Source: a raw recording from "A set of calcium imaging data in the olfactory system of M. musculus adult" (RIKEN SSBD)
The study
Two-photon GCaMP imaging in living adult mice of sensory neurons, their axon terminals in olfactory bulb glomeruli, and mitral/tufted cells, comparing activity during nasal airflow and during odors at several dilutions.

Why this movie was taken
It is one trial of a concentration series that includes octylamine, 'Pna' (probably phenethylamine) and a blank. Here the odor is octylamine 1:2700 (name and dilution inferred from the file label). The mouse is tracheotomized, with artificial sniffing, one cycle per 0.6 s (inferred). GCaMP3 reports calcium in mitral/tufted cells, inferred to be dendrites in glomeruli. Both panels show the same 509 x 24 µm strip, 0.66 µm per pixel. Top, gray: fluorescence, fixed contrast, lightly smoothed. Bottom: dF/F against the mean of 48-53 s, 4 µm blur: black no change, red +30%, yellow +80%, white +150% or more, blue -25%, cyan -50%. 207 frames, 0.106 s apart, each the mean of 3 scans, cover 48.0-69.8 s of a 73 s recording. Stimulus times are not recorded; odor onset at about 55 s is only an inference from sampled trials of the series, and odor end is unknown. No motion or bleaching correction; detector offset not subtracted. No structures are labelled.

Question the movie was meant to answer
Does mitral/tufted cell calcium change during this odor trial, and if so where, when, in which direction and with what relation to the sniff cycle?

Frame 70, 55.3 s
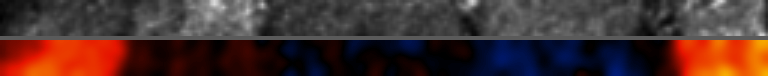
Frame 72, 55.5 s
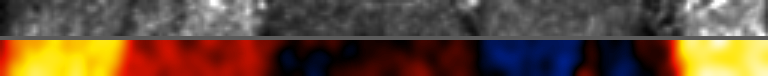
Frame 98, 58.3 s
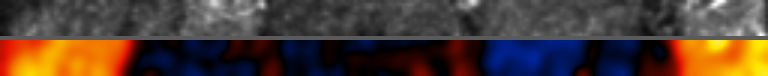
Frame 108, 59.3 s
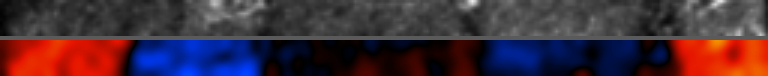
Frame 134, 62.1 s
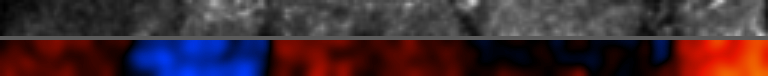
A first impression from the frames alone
One glomerular territory moves from shallow suppression to slow, growing excitation within a single odor trial. Frames: the territory sits about 5-12% below baseline from odor onset. It eases from about 60.6 s, while the end tufts are still driven, reaches baseline at about 62 s, crosses into excitation near 63.5 s and reaches 28-33% from 67.8 s. The change stops at the territory's borders. The early-phase glomeruli decline after about 67 s, so global drift or light scattered from the stronger tuft does not explain it. The recovery starts before the last puff-locked odor peaks, so simple release at odor end is also a poor fit. Inference: a slowly building odor input (late-arriving or low-affinity), waning inhibition, or receptor block giving way to activation. Caveat: its level was already sinking before odor, and the no-odor trial shows shifts in this territory of up to about 25% above baseline.

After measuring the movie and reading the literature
A glomerulus answers octylamine seconds late, off-beat
In one mouse, one smell-processing unit of the olfactory bulb brightened slowly only seconds after octylamine began, in both of two octylamine trials, earlier and more in the stronger one, and its sniff rhythm came back about a quarter to a third of a sniff later than before.

In this strip three of five territories answer octylamine promptly near 55.3 s. One broad territory does not. At 1:2700 its mitral/tufted calcium lies about 10% below baseline, crosses zero at 62.1 s and reaches about +31% by the end. The ramp is real: +38% from 60 to 68 s, against -19 to +15% over any 8 s of the blank. Two parts of the first report shrink. Some of the early dip was pre-odor sinking, and no dip occurs at 1:300. The recovery before odor end, +3 to +5%, lies inside odor-free wander.

The late rise occurs in 2 of 2 octylamine trials and 0 of 3 others (one blank, two with the other odor, probably phenethylamine). At 1:300 it begins near 59.5 s, before the presumed odor end at 61-62 s, exceeds all 337 odor-free windows, and reaches about +73%. There, offset cannot be the only trigger. Earlier and larger at the higher dose is one trial against one.

The territory's sniff rhythm nearly disappears during early octylamine and returns about 95-120 degrees late, 0.15-0.20 s, in 2 of 2 octylamine trials and 0 of 3 others; two detrending methods agree. That excludes scattered light and argues against simple return of the airflow response. Phase jumps are not unique to it: the right tuft shows large ones after Pna at very low amplitude.

Other results weaken a territory-specific story. Late rises also occur in the second-left and right glomeruli at 1:2700 and in the second-left after Pna 1:2700. The blank steps up at 62 s in two other regions, so flow may change then. Baseline phases differ between octylamine and other trials, possibly from residual odor.

The best account is a weak octylamine drive that builds over seconds and persists on lingering odor; the right glomerulus stays active after octylamine but not after Pna. Offset release and sniff-locked inhibition of a steady drive remain open. Mechanism is untested: no sensory axons, no inhibitor, no stimulus trace, no repeats.

Could processing produce it? Averaging three scans and 4 µm blur smooth but cannot make a territory-bounded ramp. Baseline choice and the unsubtracted offset or display black level change its size: gray gives +51%, color +31%. The excerpt ends at 69.8 s, so the full course is unseen; no depth-motion correction was applied.

The nearest opened paper, PMC8059884, already reports slow facilitating, biphasic and concentration-recruited responses. What is left is the 4-7 s delay with a later sniff phase, in one territory of one mouse. The source paper could not be read and its Figure 6/S6 may plot these trials.

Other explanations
Release from inhibition or odor-offset rebound (0.2): fits 1:2700 timing, and a second glomerulus that was suppressed also rises after odor. Against: at 1:300 the rise precedes odor end, starts from no suppression (T1 -1%), and the old phase does not return.

Steady excitation cut by sniff-locked inhibition from neighbors (0.15): T's late rhythm is 116-180 deg from active neighbors, toward antiphase. Not separable from late-phase sensory input here.

Clearing of a high-dose block (0.05): T is non-monotonic with Pna (sustained +64% at 1:2700; brief burst then -10% at 1:100), but washout predicts a later rise at the higher octylamine dose; the opposite was seen, n = 1 each.

Drift, focus, bleaching, scatter, or display (0.05 jointly): blank T drifts oppositely (+13 then -9% in T1), mean-image shift is small, and late T is 116-174 deg from the right tuft, so scatter is excluded. Focus change in depth was not measured directly, but a territory-bounded 2 of 2 rise with a phase change is hard to get from it.

Flow change or line carry-over (0.05): the 62 s step in blank and differing baseline phases make this live. The blank step does not lift T, and Pna contamination should keep T's usual phase. Not excluded.

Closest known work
Nearest: PMC8059884 (Moran et al. 2021; passages opened): artificial inhalation and awake mice; dendritic glutamate and calcium of mitral/tufted cells show slow 'facilitating' rises, suppression, biphasic responses (3.5% of pairs) and prolonged responses after odor; higher concentration recruits slowly increasing responses in weakly responsive glomeruli. Same: slow, dose-recruited glomerular excitation. Left as new: a start delayed by about 4-7 s with octylamine and a later sniff phase in the same territory; neither is described in the passages read.

PMC8578712 (passages opened): slow patterns persist partly after blocking multisynaptic excitation, and suppressive calcium responses were then replaced with a slow tonic increase; fits drive masked by inhibition. Different odors and protocol.

PMC3578271 (passages opened): juxtaglomerular OFF cells and rebound firing. Differs: cell type, and the 1:300 rise precedes odor end.

PMC11908152 (passages opened): non-monotonic concentration responses; matches T with Pna, not the late rise.

PMC9352350 (passages opened): phenethylamine drives TAAR4 glomeruli; T is not identified.

PMC6397952 (abstract only): cells selective for concentration increments or decrements.

PMC7335155 (passages opened): mixture antagonism; does not test single-odor block turning into activation.

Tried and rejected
Scatter from the right tuft: rejected by phase and by the low gap. Drift as source of the full ramp: rejected against blank 8 s changes. A pre-offset start at 1:2700: tested and not established. Odor offset as sole cause: rejected at 1:300 only. Washout through an inverted-U window: disfavored by dose order, n = 1 each. Early suppression common to both doses: not supported. Detrending as source of the phase delay: a second method and half-splits agree. My earlier wording that phase jumps are confined to this territory: true of the two octylamine late periods, not of all movies. Opening an intermediate-dose file: refused.

